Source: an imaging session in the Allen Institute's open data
# Each picture sets its own level of inhibitory activity in the visual cortex of an impatient mouse

A picture flashed every three quarters of a second might be expected to produce a train of brief responses. In the inhibitory neurons of this mouse's primary visual cortex, that train rides on a standing level of activity that depends on which picture is being repeated. Nine cells in ten have such levels in their calcium signal, including most of those with no net response to the flashes. For about a fifth of the cells, the stream of pictures mainly holds activity down, and they surge when it ends.

The mouse made this easy to see. It licked too early so often that it kept postponing its own trials, and a single picture typically repeated for about 16 s and sometimes for more than two minutes. Its hundreds of premature licks also exposed inhibitory cells that become active as a lick begins, even in front of a blank screen.

## The cells and the task

Cortical inhibition comes from several families of neurons. Parvalbumin cells restrain the cell bodies of excitatory neurons, and somatostatin cells restrain their dendrites. VIP cells mostly inhibit somatostatin cells. Layer 1, just under the surface, has its own inhibitory cells among the axons arriving from distant areas. In this four-month-old male, the calcium indicator jGCaMP8s was targeted to inhibitory neurons of all families. Any assignment of a cell to a family below is therefore a guess.

The recording covers 526 cells at eight depths from 35 to 300 µm, in a column 400 µm wide, each sampled about 9.5 times a second. The top two depths correspond roughly to layer 1 and the rest to layer 2/3 and its lower border. Activity is given in points, where one point is a fluorescence change of 1% of baseline (% ΔF/F in the figures).

The mouse was at a late training stage of a change-detection task. One of eight natural pictures, here called A to H, appeared for 0.25 s, followed by 0.5 s of grey, over and over. Licking within about 0.72 s of a change of picture earned water, and licking early restarted the trial. Five minutes of grey screen came before and after the hour-long task. A 30-second film, shown ten times, ended the session.

The mouse began a bout of licking about every 4.3 s and spoiled 668 of 835 trials. Yet it was watching. It licked within 0.75 s of 84% of changes, against 29% of repeats that came after a similar wait. It earned water on 110 of 143 changes, and on 24 of the 33 misses it licked less than half a second too late. It moved faster than 2 cm/s for only 8% of the task.

## Pictures set standing levels

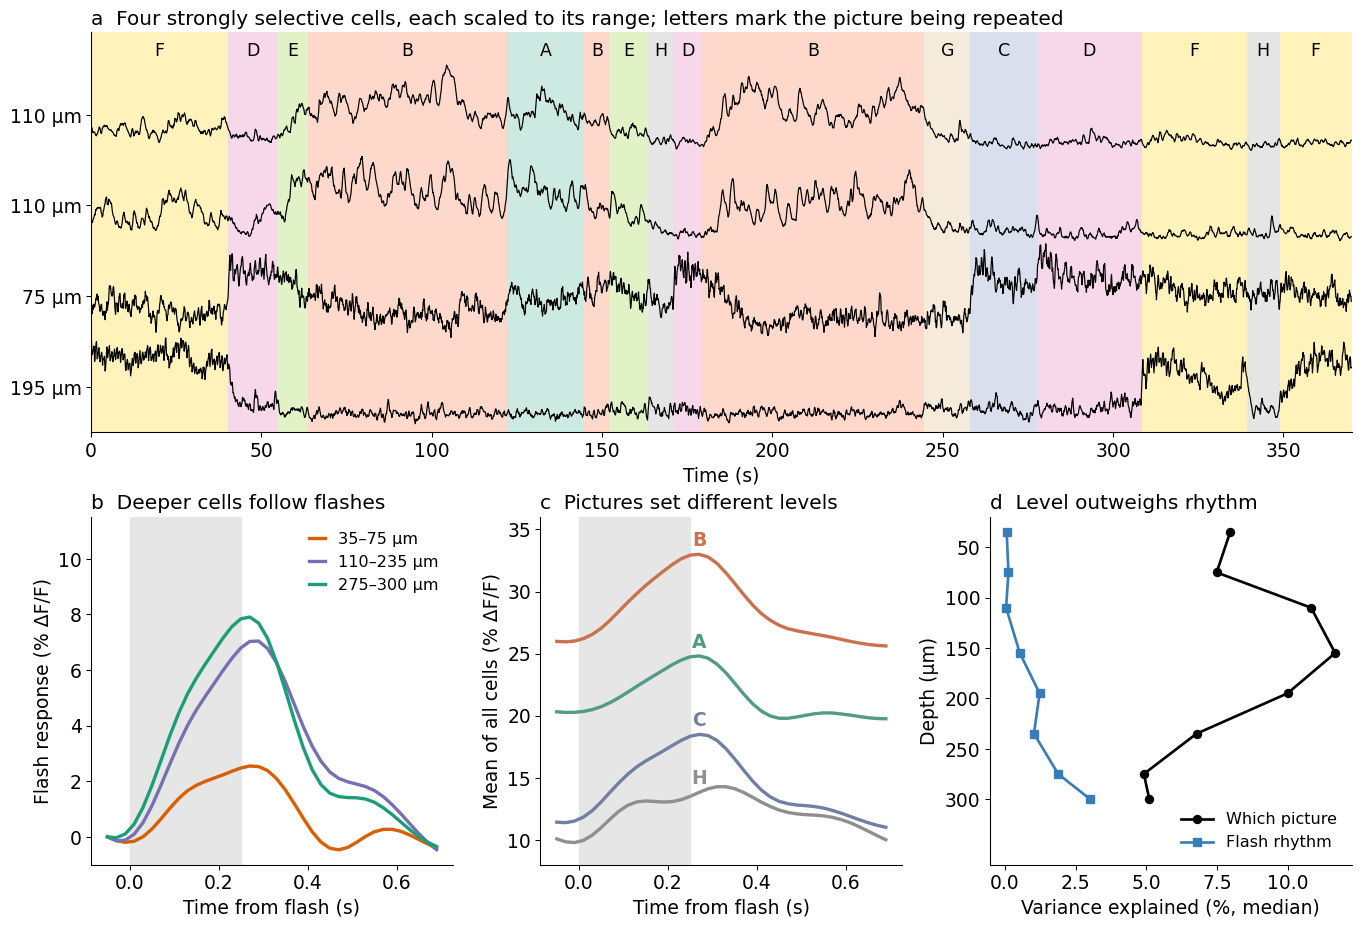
Late in the grey gap between flashes, 478 cells (91%) sat at a level that depended on the picture being repeated. In the median cell, the highest and lowest levels were 22 points apart, on trials separate from those used to rank the pictures. Its response to a flash of its best picture was only 6 points. Picture identity accounted for more of the calcium signal than the flash rhythm did in 82% of cells, though typically for only about 9% of its variance.

From the fourth flash of a picture onward, activity in a single grey gap identified that picture without error, where chance is one in eight. The pattern was slow to turn over. In the first gap after a change, the cells still indicated the old picture 76% of the time. In the second gap they indicated the new one 76% of the time. The differences between pictures were barely diminished after 30 repeats.

The levels kept their pattern when the mouse sat still (median correlation 0.91) and between the two halves of the hour (0.83). In 82% of all cells they survived an allowance for wheel movement, overall population activity and the glow of surrounding fibres, the neuropil.

Calcium lingers, which flattens brief responses and favours steady ones. In firing inferred from the calcium, the best flash response was about as large as the span of levels, and about 70% of cells still distinguished the pictures late in the gap. Even that does not prove that the cells fire through the gap, because a decay time of about 2.5 s would let flash responses pile up to the typical level. That is plausible here, since an old picture's imprint took about 1.5 s to halve.

Simple pile-up is unlikely to be the whole explanation, however. Pictures B and C evoked almost the same average flash response, 5.3 and 5.0 points, yet held the population at 26 and 11 points. A cell's ranking of pictures by level also agreed only loosely with its ranking by flash response (correlation 0.32, whereas the two rankings repeated themselves at 0.82 and 0.54).

The safe reading is that each picture sets a different average rate in most cells. Probably each picture recruits its own set of excitatory neurons, if only because the pictures differ in brightness and contrast over this patch of the visual field. Inhibitory cells may then sharpen the differences by suppressing one another.

## Layer 1 registers the picture but barely follows its rhythm

Flashes excited 399 cells and suppressed only 16. The excited fraction rose with depth: 45% at 35–75 µm, 83% at 110–235 µm and 90% at 275–300 µm. Median responses were 1.3, 4.3 and 6.0 points, and less than half that with the neuropil subtracted in full. Among the brightest cells, which neuropil affects least, the middle and deepest groups no longer differed. The contrast with the surface remained, with 41% excited there and about 80% below.

The superficial cells were nonetheless visual. Of these 132 cells, 87% had picture-dependent levels, with a median span of 27 points, against 29 at middle depths and about 16 in the deepest cells. By themselves they identified the picture in 98% of gaps.

The visual signal of inhibitory cells near the surface thus mostly reflects what has been on the screen for the last few seconds, while deeper cells also mark each appearance. A likely cause is that deeper cells receive strong, fast input from layer 4 and its local targets. Layer 1 cells pool more distant inputs, and in auditory cortex some are known to inhibit the tips of pyramidal dendrites for prolonged periods (Abs and colleagues, 2018). Slower calcium handling in superficial cells could add to the difference.

## Some cells are held down by the pictures

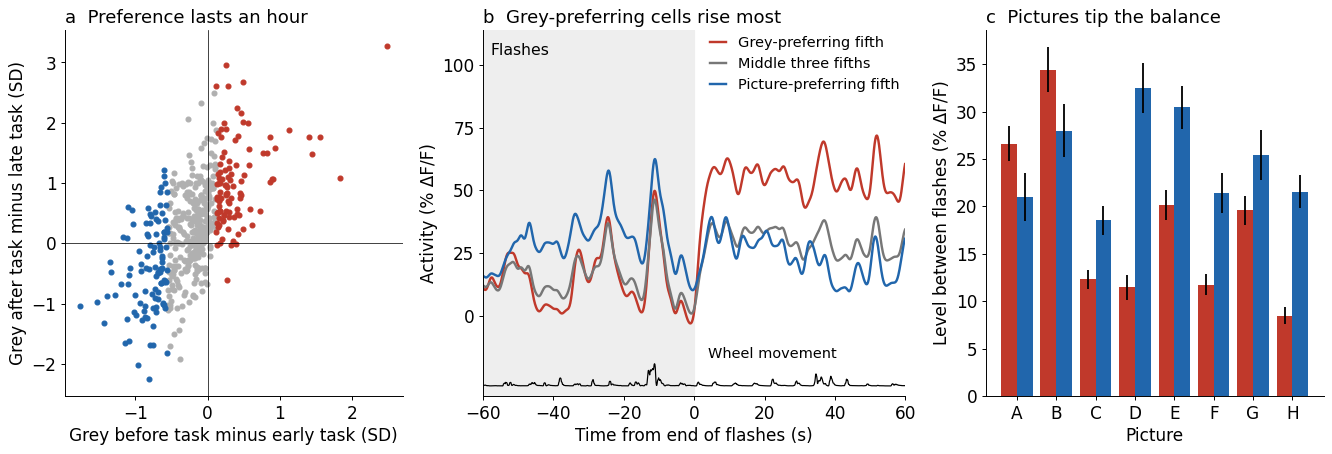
Cells ranged continuously from those more active during the task to those more active on a plain grey screen. Their preferences before the task predicted their preferences an hour later (correlation 0.63, with the mouse still). A steady drift in the recording would have given the opposite sign, because grey came first in one comparison and last in the other.

The fifth of cells that most favoured the opening grey period, 105 in all, surged when the flashes ended. They averaged 14 points in the last minute of the task and 55 in the following minute. Half of the rise came within about 1.5 s of the first missing flash. The mouse did not run in that minute, and it went on licking. Over the whole later grey period, 102 of these cells exceeded their late-task level. The fifth at the opposite extreme fell from 31 to 22 points across the same two minutes.

Release from suppression is probably only part of the surge. In all, 71% of cells rose, the middle three fifths from 16 to 29 points, perhaps because the sudden pause aroused the mouse. Such a general rise predicts nearly half of the surge in the grey-preferring cells, which had averaged only 32 points on the opening grey screen. But the start of the task also points to suppression. The cells that most favoured the closing grey period had fallen from 33 to 6 points between the minutes before and after the first flash.

Individual pictures tipped the balance between the two extreme groups. Grey-preferring cells stood at 27 and 34 points during pictures A and B, but at only 8 to 12 during C, D, F and H. Picture-preferring cells were highest, at 30 to 32 points, during D and E. For grey-preferring cells, a favourite picture may simply be one that suppresses them least.

Grey-preferring cells made up 35% of the superficial cells and about 15% of the rest. Running raised them by 34 points, against 20 for the opposite group. This profile resembles that of VIP cells. In other work, VIP cells favour weak stimuli, with contrast preferences complementary to those of somatostatin cells (Millman and colleagues, 2020). In this same task they are suppressed by familiar pictures and ramp up when a flash is omitted (Garrett and colleagues, 2020). Mutual inhibition between the two families could produce the balance seen here.

The match is imperfect. On average, the grey-preferring cells still gave a small positive response to each flash. Only 24 of them climbed during the second half of the gap, as VIP cells often do. The group probably mixes several types, including layer 1 cells.

## A change recruits even the superficial cells

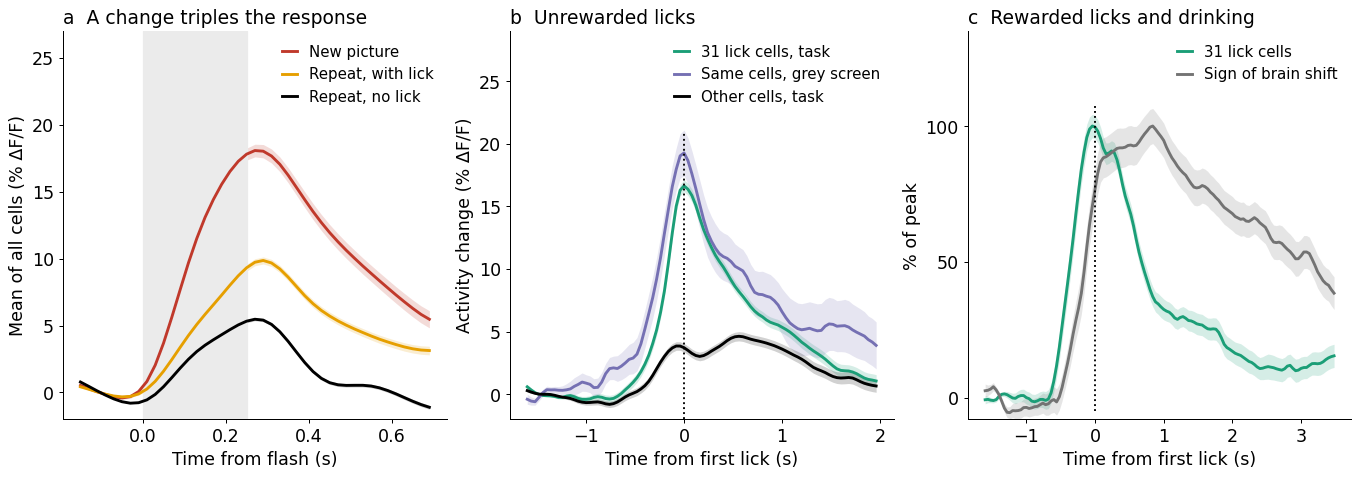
The first flash of a different picture raised the population by 14.8 points, against 4.4 for a repeat. The response began within about 60 ms and was back near its usual size by the next flash. Licking explains only part of it. Repeats that drew a lick gave 7.4 points, and 396 cells responded more to changes than to those repeats.

A change added nine or ten points at the top and bottom of the column alike. Superficial cells averaged 1.7 points for a repeat, about 5 for a repeat with a lick and 11.6 for a change. The deepest cells went from 5.8 for a repeat to 14.8 for a change. The gain near the surface is nearly sevenfold only because repeats do so little there. Superficial cells can therefore respond briskly, and their weak response to repeats is not just a sluggish indicator.

The nine changes that drew no lick within 1.5 s still evoked 10 points, compared with 15 for those that did. Larger responses did not bring faster licks. The probable mechanism is adaptation: repetition weakens the inputs carrying one picture, and a different picture arrives through rested ones. A model built on depressing synapses matches neural activity and errors in this task better than one built on persistent firing (Hu and colleagues, 2021). That is a reason not to treat the standing levels as the memory the mouse uses.

## Some inhibitory cells join the start of a lick

Around 534 premature lick bouts, 331 cells rose above what the flashes alone would predict, most by only a few points. At the top of this continuous range, 31 rose by more than half their usual standard deviation, or about 14 points. Cells picked this way on half the bouts responded just as strongly on the other half. The rise began about 0.35 s before the tongue touched the spout and peaked at contact.

These cells all responded to flashes too, but their lick response needed no picture. They rose by 16 points when the mouse licked at the plain grey screen, and did so on 35 of 39 occasions. Across all cells, the lick pattern on grey matched that in the task (correlation 0.78). Wheel twitches without a lick raised the 31 cells about half as much as licks did.

The circuit gave little advance warning. Half a second or more before contact, the population distinguished a coming lick from continued waiting with a score of 0.56–0.58, where 0.5 is chance and 1 is perfect. Time since the last lick did as well. The score reached 0.84 only 0.15 s before contact, when the wheel was already beginning to move.

Licking also appears to shift the brain. Outlines clipped by one edge of the imaged field dimmed sharply at licks, and 59 cells that seemed inhibited by licking cannot be trusted for that reason. The strong increases hold up better, though motion may supply part of them. They measured 12 points on the licks with the least sign of a shift and 16 on those with the most. At rewarded licks, where they merge with the response to the change, they faded within about a second, while drinking and the shift continued. Although 23 of the 31 cells lay at 275–300 µm, that depth bias weakened greatly once motion was allowed for.

The signal probably reports the launch of a movement, through a copy of the motor command or feedback from the face. A blink or eye movement could also contribute. Nothing here suggests that these cells make the decision. Nor did the population clearly signal a missing reward. Activity after licks that came just too late did not differ reliably from that after slow rewarded licks, and the small excess went with wheel movement.

## One slow fluctuation moves nearly every cell

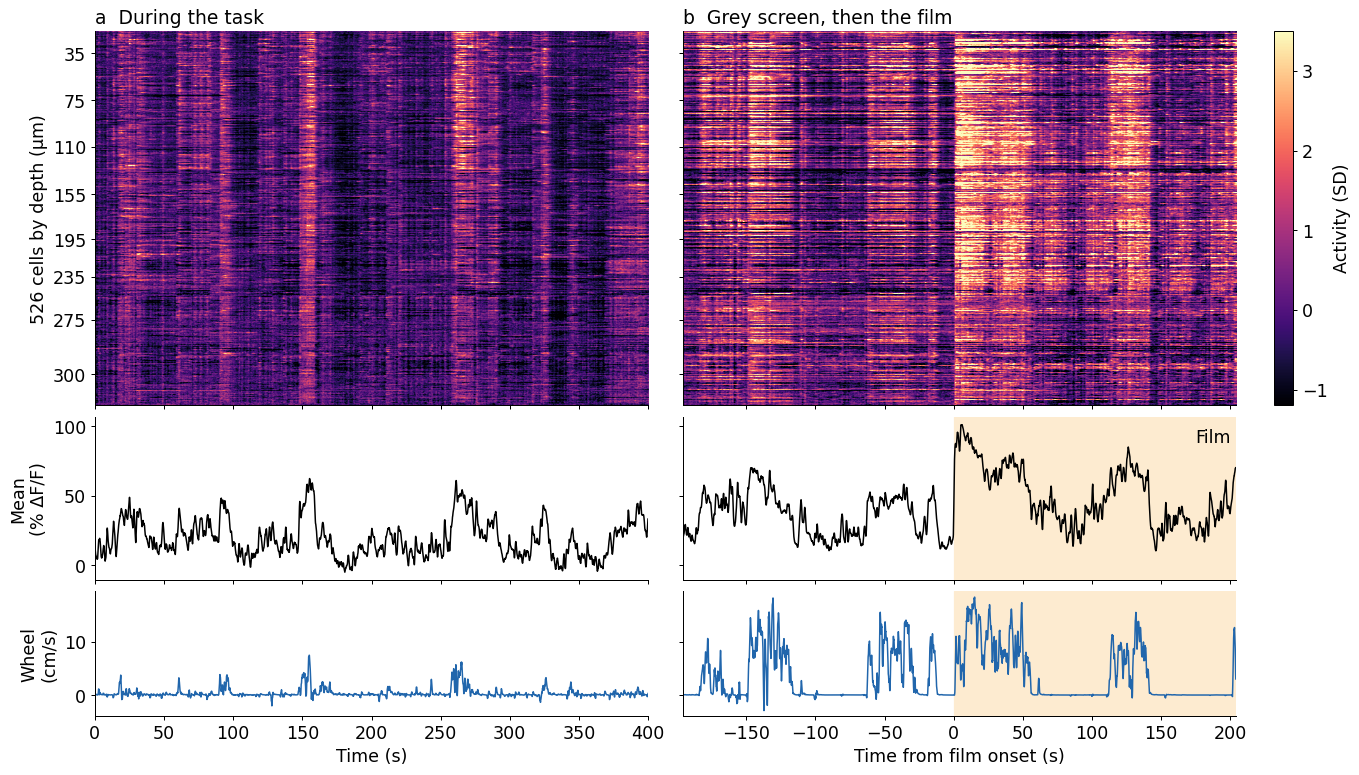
Beyond their average responses to the pictures, the cells rose and fell together over about five seconds. One shared fluctuation carried 34% of the remaining variance, and 513 of the 526 cells followed it in the same direction. It spanned the whole column. Neighbours within 50 µm had a correlation of 0.38, and cells more than 300 µm apart still had 0.31. Even with the surrounding neuropil subtracted in full, the fluctuation carried 27%.

Although the mouse seldom ran, its shuffles and short walks predicted half of this fluctuation. Licks predicted none of it. Locomotion raised 94% of cells, by a median of 30 points near the surface and 15 at the greatest depths. The fluctuation persisted during stillness, when it carried 25% of the variance.

Arousal is the likely driver, though pupil size was not available to test it. Other work links the state dependence of inhibitory subtypes to their acetylcholine receptors, and finds that types with more axon in layer 1 are more active during arousal (Bugeon and colleagues, 2022). That fits the depth gradient here. Despite its size, the fluctuation before a change predicted neither hit versus miss (p = 0.87) nor reaction time. This is a weak test, since the mouse stayed engaged throughout and most misses were merely late.

## The film shows how much range the task left unused

The strongest population activity of the session came after the task. When the film began, the average cell jumped from 24 to 79 points within 0.6 s, before the wheel had started to turn. The population peaked at 100 points six seconds in, whereas its maximum during the entire task was 63. More than a third of the cells (37%) reached their session peak during that first 30-second showing.

The mouse then ran, but speed does not account for the size of the surge. At about 10 cm/s, the population averaged 90 points early in the first showing, 66 in later showings and 52 on the grey screen. Continuous visual motion, rested inputs and surprise probably combined. The onset happened only once, so their shares cannot be separated.

The film also left almost no cell unaccounted for. In all, 508 cells followed its content reproducibly, including 102 of the 111 that had no net response to a flash. The average over pictures had hidden much in those 111, since at least 50 responded to flashes of particular pictures and about 80 to a change. Only five cells showed no flash response, no picture preference and no film response. Nearly every cell recorded was therefore visual in some way, although wholly silent cells may never have been detected.

All of this comes from one mouse on one day, so it cannot show whether training created the standing levels. It does suggest a testable idea. If the grey-preferring and picture-preferring cells belong to families with different targets, then each repeated picture sets both how much inhibition the excitatory neurons receive and where on those neurons it lands.

